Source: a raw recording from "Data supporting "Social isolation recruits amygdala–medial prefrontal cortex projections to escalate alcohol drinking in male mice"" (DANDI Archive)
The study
The authors image neurons of the basolateral amygdala or medial prefrontal cortex in male mice, before or during social isolation, in a cued drinking task and a resident-intruder task, to ask how isolation and the amygdala-prefrontal pathway affect alcohol drinking and neural responses to alcohol and social contact.

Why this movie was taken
It is one of many resident-intruder recordings, here from mouse M1-3 (C57BL/6J) before isolation, on a stimulation day. Prelimbic cortex expressing GCaMP7f (brighter when a neuron is active) is imaged by one-photon miniscope through a GRIN lens in the freely moving animal. Chrimson-expressing amygdala axon terminals there receive 20 Hz red light; the clip lies within this 5-minute period. An unfamiliar juvenile was added roughly 50 s before the clip and stays throughout; contact times are not stored. Left: background-filtered fluorescence. Right: each pixel minus its 25th percentile in the clip (a difference, not dF/F). The clip has 200 frames, 0.3 s apart, each averaging 3 raw frames, 0 to 59.7 s. Motion and bleaching are uncorrected, so movement can also alter the right panel. No scale; orientation may be rotated or mirrored. There is no unstimulated period for comparison. The clip was not chosen for its content and may be uneventful.

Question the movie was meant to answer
What activity, if any, do prelimbic neurons show while a juvenile is present and amygdala terminals are stimulated, and where and when does it occur?

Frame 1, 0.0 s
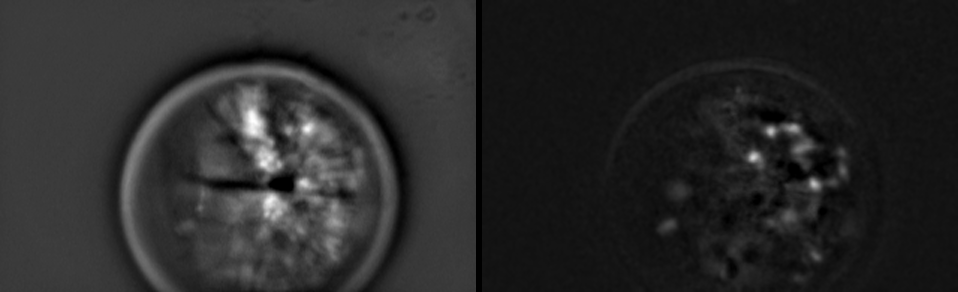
Prelimbic pyramidal cells and interneurons integrate local cortical input with long-range input, including axons from the basolateral amygdala. When a GCaMP7f-expressing neuron spikes, calcium enters through voltage-gated channels and the sensor brightens, then fades over a fraction of a second to seconds as calcium is cleared. Red light at 20 Hz should depolarise the Chrimson-expressing amygdala terminals and drive glutamate release. In other work this input excites pyramidal cells but also recruits interneurons that inhibit them, so the net effect could be sparse activation, suppression or both. The juvenile adds social and sensory drive, and without an unstimulated period the two cannot be separated here.

The network is already active, but in a patchy way. Several compact, probably soma-sized spots stand above their own low level, most of them clustered on the side of the lens with the richest fluorescence, beyond the dark branching shadow that is probably a blood vessel. Two fainter, isolated spots lie across the vessel in the dimmer tissue. Dark patches among the active cells are below their 25th percentile, so those sites will be brighter for most of the clip; lower calcium now is one explanation, tissue displacement another. One frame cannot show whether the bright cells are rising or decaying.

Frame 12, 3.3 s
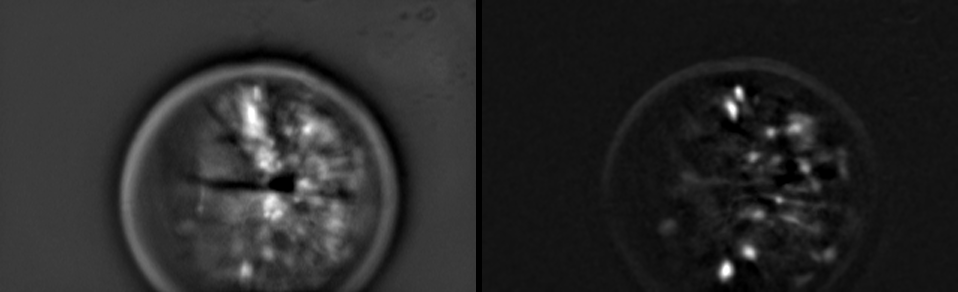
Activity is shifting from one small set of prelimbic neurons to another, rather than the whole population rising together. Within about 1 s, a cell near the lens margin and another near the opposite edge of the visible field switch on. Both are bright at 3.3 s, joined by close neighbours: one beside the first cell by about 2 s, another near the second by 2.7 s. The cell near the opposite edge climbs throughout, so calcium is probably still entering through repeated or burst firing. Meanwhile, the bright cell in the central field peaks at about 0.9 s and has lost only some 40% of its signal by 3.0 s, and the two isolated cells across the vessel fade. GCaMP7f itself can halve in about 0.3 s after a brief response (fly visual neurons, PMC10060165). So slow calcium clearance or tapering firing stretches these signals, and brightness alone does not show that a cell is still firing.

These staggered onsets argue against a single synchronised response, although ongoing 20 Hz amygdala input could still bias which cells fire, alongside local inhibition and social drive. The streaks parallel to the vessel, appearing as the lens rim also changes, are better explained by movement than by active dendrites.

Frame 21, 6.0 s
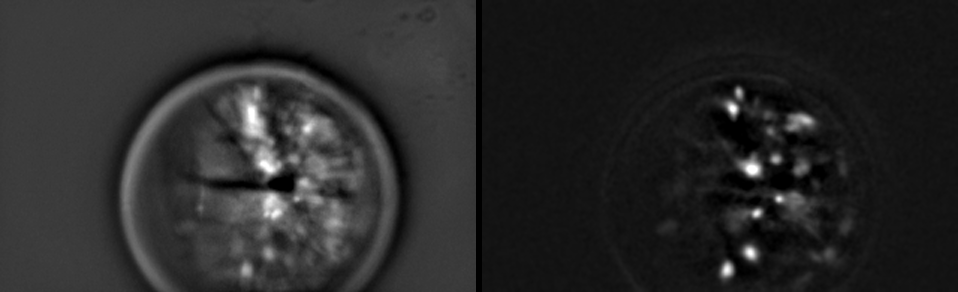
Another prelimbic neuron is being recruited while earlier members of the active set stay bright. A soma-sized cell beside the central vessel shadow starts brightening at about 3.6 s and climbs steadily to become one of the strongest signals by 6.0 s. GCaMP7f rises much faster than this after a single spike, so the ramp of more than two seconds probably reflects calcium summing over repeated or accelerating firing. Across the vessel, a smaller cell brightens sooner, is strong from about 4.2 to 5.1 s, and is fading by 6.0 s, while its neighbour, which has climbed slowly since the first seconds, still rises. These opposite trends fit separate activity better than a common shift of the tissue, although the changing lens rim and streaks show that some movement continues.

The cells near the two edges of the field remain bright but have lost some signal by 6.0 s, probably as firing slows. Because signals here fall over seconds, much of that brightness may be calcium from earlier bursts. Amygdala input, local recurrent excitation or social drive could have triggered them.

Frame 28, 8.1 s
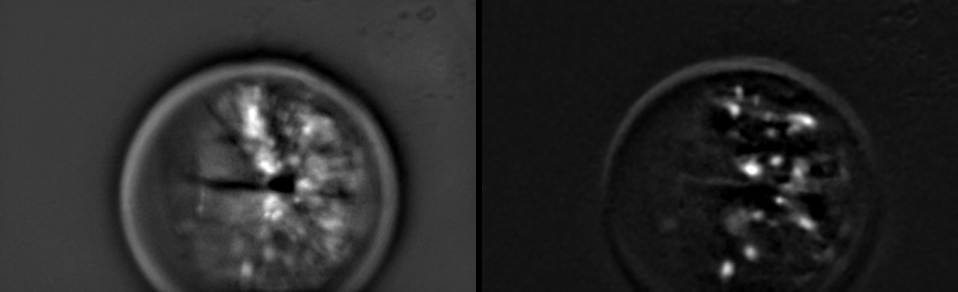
Prelimbic activity is still turning over cell by cell. A new soma-sized, slightly elongated source, across the vessel and farther toward the lens margin, emerges from diffuse haze between 6.6 and 7.2 s and is still brightening at 8.1 s. Its rise over more than a second fits a burst or continued firing that keeps calcium entry ahead of clearance. The strong cell beside the vessel stops climbing at about 6.9 s and has lost some 15% of its signal by 8.1 s. Its steady look on the display is a brightness ceiling, so its firing has probably already slowed rather than reached a balance with extrusion.

Meanwhile, the small cell across the vessel keeps fading, and a cell farther from the vessel on that side dims gradually over the two seconds, probably because firing has slowed and calcium is being cleared. Different cells start, peak and decay under the same nominal 20 Hz drive, so local inhibition, intrinsic excitability or social input probably shapes who responds.

At 8.1 s the lens rim and vessel edge shift too, so the new dark bands and altered haze are probably movement rather than sudden inhibition.

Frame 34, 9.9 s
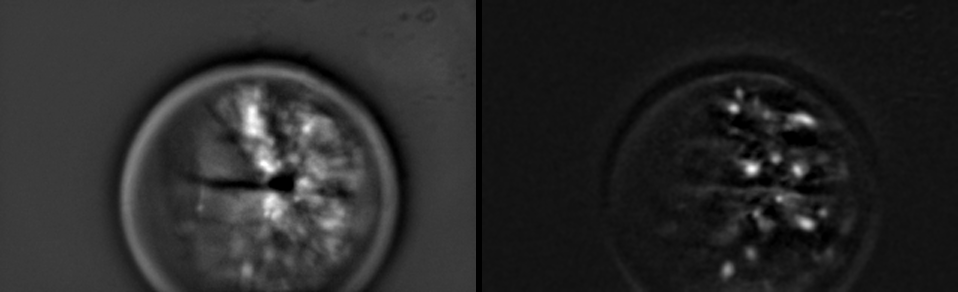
Most of the active set is winding down slowly rather than being replaced. The strong cell beside the vessel and the groups near the lens margin stay bright throughout, but the strong cell loses roughly another 15% by 9.9 s. Its decline is smooth and gradual, as expected if an earlier burst is clearing slowly, and continued firing is not needed to explain its brightness.

The clearest new event is brief. Across the vessel, a small source emerges from haze at about 8.7 s, remains distinct to about 9.3 s, then weakens by 9.9 s, a time course that fits a short burst followed by calcium clearance. The two compact cells farther from the vessel on that side also dim, probably as their firing slows. Slow and brief transients therefore coexist under the same nominal 20 Hz amygdala drive.

The lens-rim signal fades by about 9.3 s and reverses by 9.9 s while dark patches shrink and vessel streaks return. This supports movement as the source of much of that darkness, and makes small dimming uncertain.

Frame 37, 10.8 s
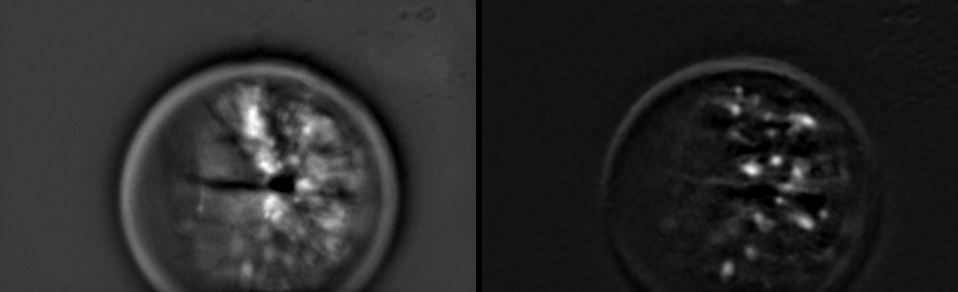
The same prelimbic neurons mostly remain bright, and one small cell is being driven again. That cell, next to the strong cell beside the vessel, had been fading until about 9.9 s and then brightens steadily to 10.8 s, so new spikes are probably adding calcium. The strong cell continues its slow decline, and the neighbour on the small cell's other side weakens slightly. These differences between close neighbours suggest separate firing, probably set by each cell's own mix of amygdala, local and social input. Two fainter sources between this group and the lens margin are visible again at 10.2 s; both were already present at 6.6 s, so they are not new recruits.

At 10.2 s the lens-rim signal nearly vanishes, so the tissue is probably close to its usual position, yet the main cells stay bright. This strengthens the case that their signal is raised calcium, whether from recent or continuing spikes. By 10.8 s the rim brightens and dark bands and streaks spread along the vessel, so the new bright patch there is probably displacement, not recruitment.

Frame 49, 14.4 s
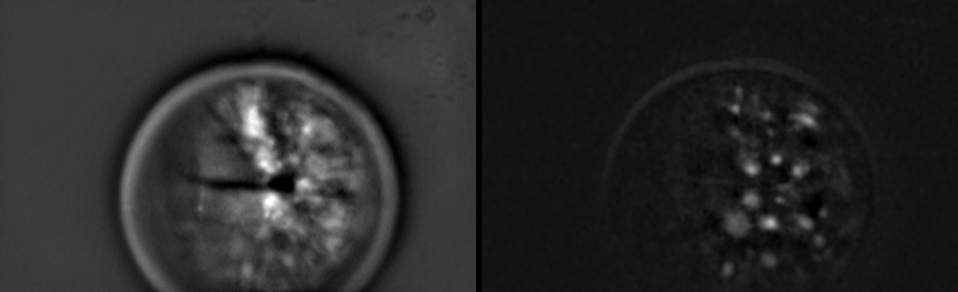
Prelimbic activity is shifting across the vessel, where several cells are recruited in sequence. A compact cell there, weak and diffuse at 10.8 s, brightens sharply between 11.4 and 12.0 s, stays near its peak to 12.6 s, then decays to 14.4 s. This fits a burst followed by slowing discharge as calcium is cleared.

As it fades, a broad, soft-edged neighbour emerges by 13.2 s. A second, nearer the vessel, and a smaller source farther away join by 13.8 s, and all persist to 14.4 s. The broad sources are probably neurons outside the focal plane, although active neuropil could look similar. Their close onsets suggest shared excitation, perhaps from amygdala, local or social input, but they are too local for a population-wide response.

The strong cell on the original side declines gradually, probably as its firing slows. The lens rim changes little while the new sources appear, so motion is an unlikely cause.

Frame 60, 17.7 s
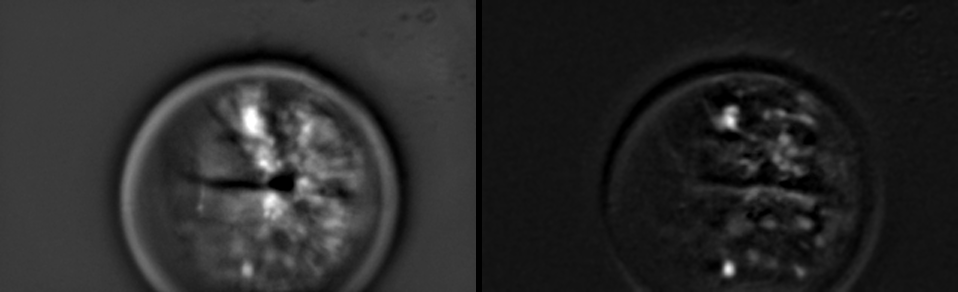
Prelimbic activity is moving outward, from the cells flanking the vessel to two sites nearer the edges of the field. On the original side, a source in the bright tissue near the lens margin appears abruptly between 15.0 and 15.6 s, then grows brighter with a compact core by 17.1 s. Its irregular outline could mean two or more overlapping neurons. Across the vessel, the small cell near the far edge, one of the first to switch on in the clip, decays to its weakest point at about 15.6 s. It then fires again, its signal rising about fivefold by 17.4 s, probably because repeated spikes add calcium faster than it is cleared. The same neuron can therefore join the active set more than once.

Meanwhile, the broad sources across the vessel fade, the one nearer the vessel first, and the compact cells on both sides weaken, as expected if firing slows. Opposite trends under nominally constant 20 Hz drive favour changing local or social input, though adaptation could contribute.

At 17.1 s the rim signal nearly vanishes while both edge sites stay bright, supporting real calcium rises. By 17.7 s movement returns, so the new streaks and patches beside the vessel are not reliable evidence of recruitment.

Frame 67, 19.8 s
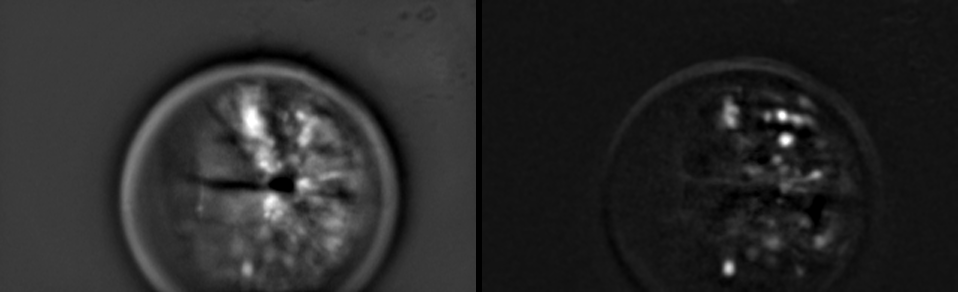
Activity is concentrating again on the original side, where prelimbic neurons between the vessel and the lens margin are recruited in a staggered sequence. One compact cell emerges from haze at about 17.7 to 18.0 s, climbs to a strong signal by 19.2 s and is only slightly lower at 19.8 s. A rise over about a second fits repeated spikes adding calcium, which then clears slowly. Its neighbour toward the margin had begun to rise slightly earlier, but brightens more slowly and is still gaining at 19.8 s, while a smaller source closer to the vessel appears from about 18.6 s.

Meanwhile, the irregular source near the margin loses its bright core, probably as firing slows, and the far-edge cell across the vessel, past its peak, begins a slow decay. Neighbours moving in opposite directions again favour cell-specific input or local inhibition over a uniform response to amygdala drive.

Rim displacement is fairly steady during the main rise, and the new cells stay bright when it reverses at 19.8 s, so motion is an unlikely cause. The dark patch that deepens across the vessel then is probably displacement.

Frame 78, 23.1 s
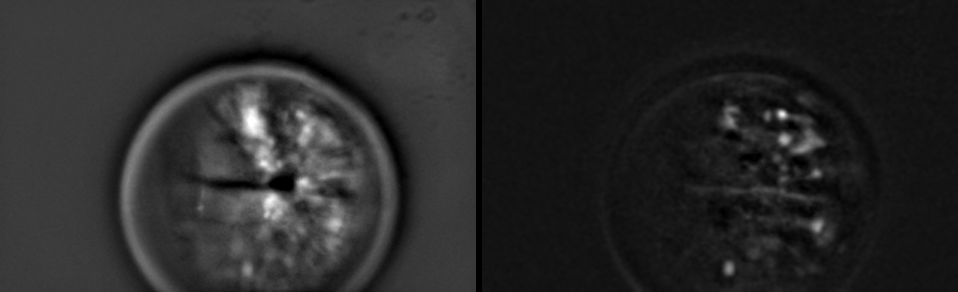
Prelimbic recruitment is spreading sideways on the original side: neurons beside the two compact cells switch on as those cells wind down. A small source is faint at 20.4 s and distinct by 21.0 s. Between 21.6 and 21.9 s, signal spreads from it toward the compact cell nearer the vessel, forming a wedge that stays bright to 23.1 s. This stepwise growth fits a second, overlapping neuron joining the first, although active dendrites or out-of-focus neuropil could look similar.

Both compact cells dim, the one nearer the vessel more, and the far-edge cell across the vessel continues a smooth fade, having lost about half its peak signal by 23.1 s, probably as firing slows and calcium is cleared. Such a gradual fall needs no sudden inhibition, though inhibition or adaptation could contribute under the same nominal 20 Hz drive.

The wedge persists while the rim signal nearly vanishes and then reverses, so motion is unlikely to explain it. Across the vessel, another neuron is recruited: a source starts to rise at about 21.6 s and is bright by 22.5 to 23.1 s. Streaks appear alongside it as the tissue shifts, but its climb is steady, which favours calcium entry.

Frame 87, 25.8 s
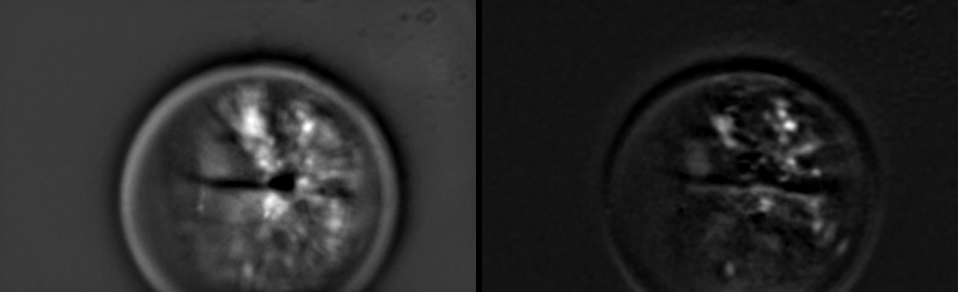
On the original side, prelimbic activity is passing to new neurons while the earlier group winds down. Beside the irregular source near the lens margin, a broader, soma-sized source appears by 24.0 s, peaks around 24.3 to 24.9 s and eases by 25.8 s, as expected from a burst followed by calcium clearance. It first appears while the rim signal is weak, so movement is an unlikely cause. Between the two compact cells, another neuron becomes distinct by 24.6 s and climbs to one of the strongest signals by 25.8 s, probably as repeated spikes add calcium, while both compact neighbours dim. A further compact neuron, between these cells and the vessel, starts at about 24.3 s and is still climbing.

Across the vessel, the source recruited around 22 s weakens after 23.4 s, as does the far-edge cell. Beside the vessel on that side, a spot rises from about 24.3 to 25.5 s and then holds as displacement varies, so it is probably another active neuron.

From 24.3 s displacement darkens the vessel again, so the wedge's narrowing and the broader source's tail cannot be read as activity alone.

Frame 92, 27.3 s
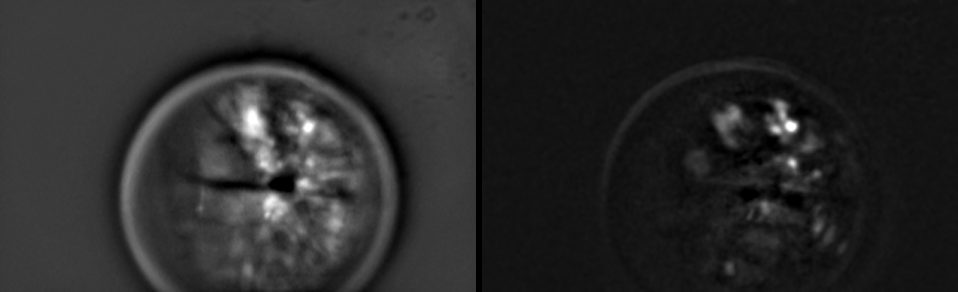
Prelimbic firing is building up in a tight cluster on the original side rather than passing to a new region. The neuron that was climbing at 25.8 s keeps brightening and is the strongest signal by 27.0 to 27.3 s, probably because repeated spikes still add calcium faster than it is cleared. A close neighbour on its inner side, weak at 25.8 s, brightens from about 26.4 s and is distinct by 27.0 s. Shared local or amygdala input could recruit both, but light scattered from the brighter cell may add to the neighbour's signal. The compact cell between the cluster and the vessel is also still rising and peaks at about 27 s.

Beside the broader source near the lens margin, a small rounded source emerges by 26.4 s and persists while the older part dims slightly, so this patch probably contains at least two neurons.

The wedge keeps fading, probably as its firing slows. Rim and vessel signals weaken from 26.4 to 27.0 s, supporting these calcium rises; by 27.3 s displacement reverses, so the new dark patches along the vessel are probably not inhibition.

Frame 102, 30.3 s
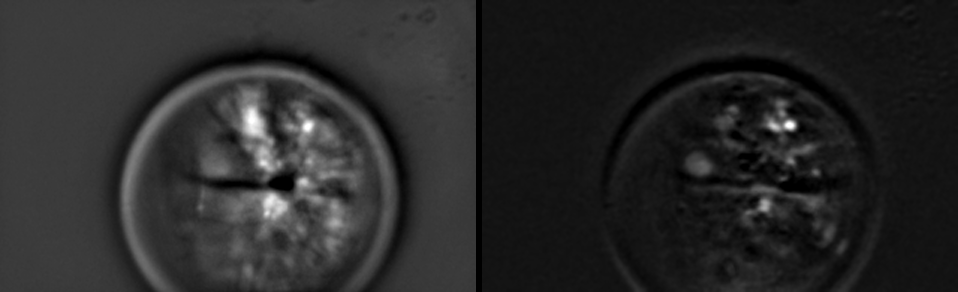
Prelimbic activity on the original side is narrowing to the tight cluster as its surroundings wind down, before a separate neuron is recruited. The cluster's strongest cell and its inner neighbour stay bright throughout but lose roughly a fifth of their signal, so slow calcium clearance after earlier bursts could account for their brightness without continued firing. The patch near the lens margin fades gradually, and the compact cell between cluster and vessel falls to about half its peak, as expected if firing slows. The far-edge cell across the vessel nearly disappears by 29.4 s. Rim signal is weak at both 28.2 and 29.4 s, so movement is unlikely to explain these declines.

Closer to the vessel's thin end, a large, round source, faint until 29.4 s, brightens at 29.7 s and further by 30.3 s. Its smooth disc suggests an out-of-focus neuron beginning a burst. Strong displacement coincides with this rise, but would more likely produce paired bright and dark edges than an evenly brighter disc. Across the vessel, the spot beside the vessel roughly doubles between 29.1 and 30.3 s, probably as that neuron fires again; the streaks around it are displacement.

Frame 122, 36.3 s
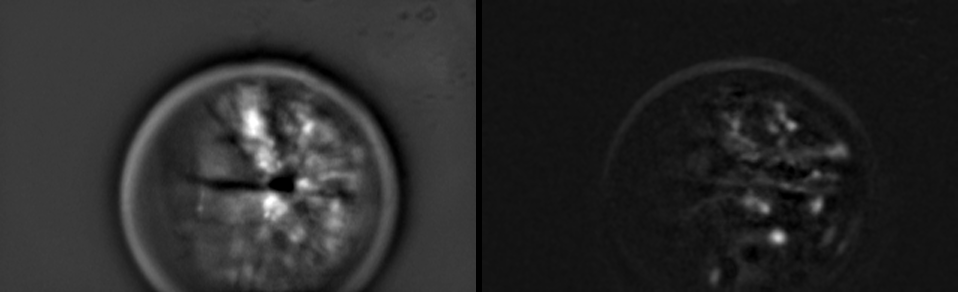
Prelimbic activity is shifting across the vessel as the tight cluster on the original side winds down. The cluster's strongest cell and inner neighbour fade progressively to 36.3 s, probably as firing slows. Near the lens margin, part of the older patch reactivates by 32.4 s, peaks as an elongated source around 33.3 s, then decays, as expected from a burst in one or two overlapping neurons. The large disc peaks just before 31 s, halves by about 33 s and is almost gone by 36.3 s, supporting an out-of-focus neuron's burst.

Across the vessel, the neuron beside it peaks at about 31.5 s and stays bright to 34.2 s through weak rim signal, confirming real activity. A far-edge source brightens by 33.3 s, then weakens; a cell toward the side margin strengthens from 34.2 to 35.4 s. Another compact cell rises from about 34.8 s, peaks near 35.7 s and has barely declined by 36.3 s despite rim reversal, favouring calcium entry over movement. These staggered onsets suggest changing local or social input on top of amygdala drive; the late streaks beside the vessel are probably displacement.

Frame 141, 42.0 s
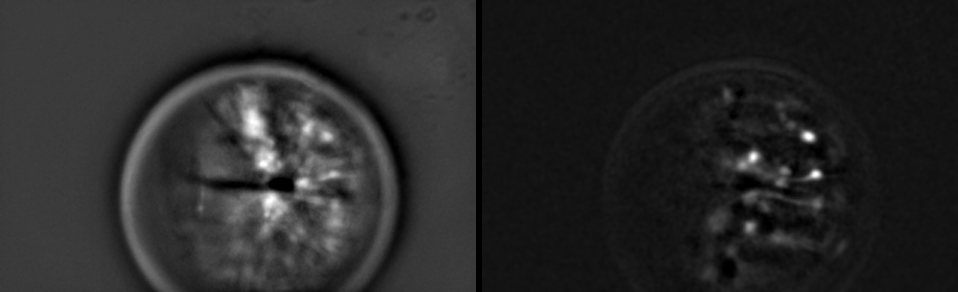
Prelimbic activity crosses back to the original side as the group across the vessel winds down. There, the compact cell that was bright at 36.3 s dims steadily, and a broad source beside the vessel flares by 37.2 s, then fades, probably as brief firing ends and calcium is cleared. A different neuron on that side is bright by 40.2 s but already decaying at 41.1 s, a burst-like transient.

On the original side, a compact cell near the vessel is faint at 39.0 s, strong by 40.2 s and near its peak at 41.1 s. A second, toward the lens margin, climbs more slowly and is still gaining at 42.0 s, probably as repeated spikes add calcium. A small source beside the vessel's branch, on since 37.2 s, outlasts the others; its tail could be a dendrite or a shifted vessel edge.

These cells remain bright as the rim signal reverses and then weakens, supporting real activity. Their differing time courses again point to cell-specific drive rather than a uniform response to amygdala input. The streak along the vessel at 42.0 s is probably displacement.

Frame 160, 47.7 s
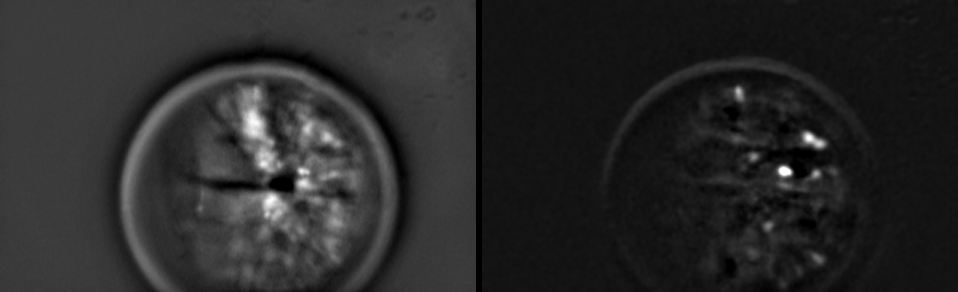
Prelimbic activity is consolidating on the original side, where a new neuron joins the strong cell toward the lens margin. Close to the vessel's branch, a cell that had taken a small step up by 40.8 s and sagged by 42.0 s climbs to the strongest signal. It keeps brightening to about 46.5 s, beyond the display's ceiling, and has only begun to decline at 47.7 s. A climb of about four seconds, through changes in rim displacement, suggests prolonged firing that keeps calcium entry ahead of clearance. The margin cell peaks at about 43.5 s and has lost about a third of its signal by 47.7 s, while a touching neighbour appears at 46.8 s and is strong by 47.7 s. Meanwhile, the compact cell nearer the vessel and its partner fade, most of the drop coming by 45.0 s, probably as firing slows.

Across the vessel, a broad, probably out-of-focus source peaks around 42.9 s and fades away; a small cell emerges only at 46.8 s. Prolonged and brief drive again coexist under constant amygdala stimulation.

The source beside the branch loses its tail by 45.0 s but keeps its body, making a shifted vessel edge likelier than a dendrite. The bands at 47.7 s accompany renewed displacement.

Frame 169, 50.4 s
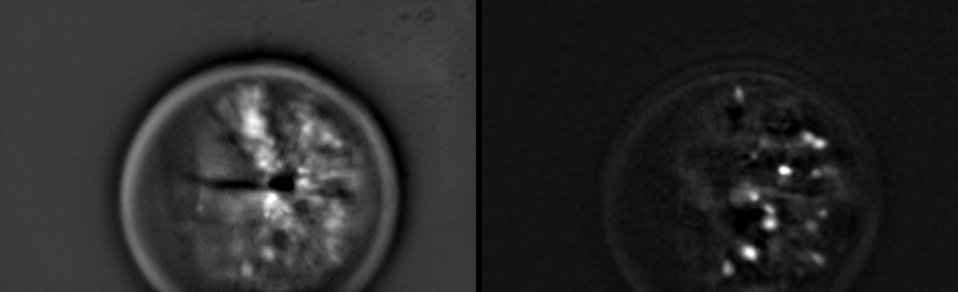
Prelimbic activity crosses the vessel again, in one of the most tightly grouped recruitments so far. On that side, the neuron farthest from the vessel and a neighbour near the field edge emerge by 49.2 s, along with a diffuse glow next to the vessel. A compact cell stands out within the glow by 49.5 to 49.8 s. The small cell noted at 46.8 s fades by 49.2 s, then rebounds strongly beside a newly active neighbour. Onsets within about a second could reflect shared excitation, from local, social or amygdala input, although the 20 Hz drive alone would not explain the timing, and independent firing could produce some such groups. The glow is probably active neuropil or out-of-focus neurons.

The original side's strong cell, though still bright on the display, has lost nearly a third of its peak signal, and the margin pair dims too, its newer member now the brighter. The source by the branch also fades. Weak rim signal and stable neighbours argue against sideways movement. The dark hollow among the new cells may be a background-filtering effect, so it is not clear evidence of inhibition.

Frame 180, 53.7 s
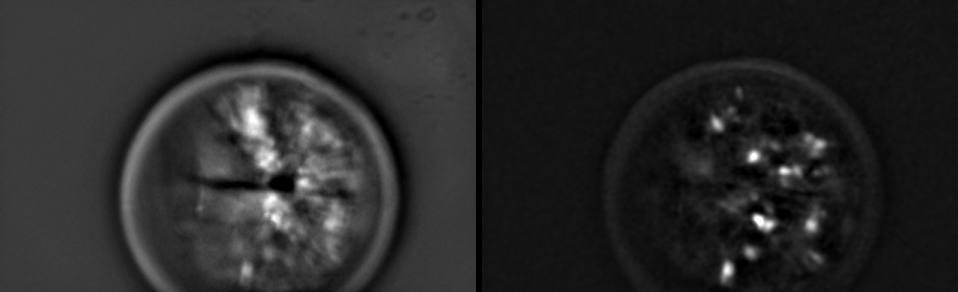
Prelimbic recruitment now spans both sides of the vessel, as several neurons switch on within about 1.5 s while others wind down. Across the vessel, a neuron touching the one that rebounded earlier appears by 52.2 s and outshines it by 53.7 s, as its partner starts to dim. A cell nearer the side margin brightens from 52.2 to 53.1 s, and the field-edge neuron strengthens by 51.6 s, then stays bright. On the original side, a neuron barely visible at 51.6 s becomes one of the strongest signals by 53.1 to 53.7 s, and another, farther from the vessel, emerges at 53.1 s. These one-second climbs probably reflect repeated spikes adding calcium.

The neuron farthest from the vessel fades steadily, as does the compact cell within the glow, probably as firing slows. Near-coincident onsets on both sides could reflect shared amygdala, social or local excitation, but the opposing declines argue against uniform drive. Established cells keep their positions through small rim changes, making movement an unlikely cause.

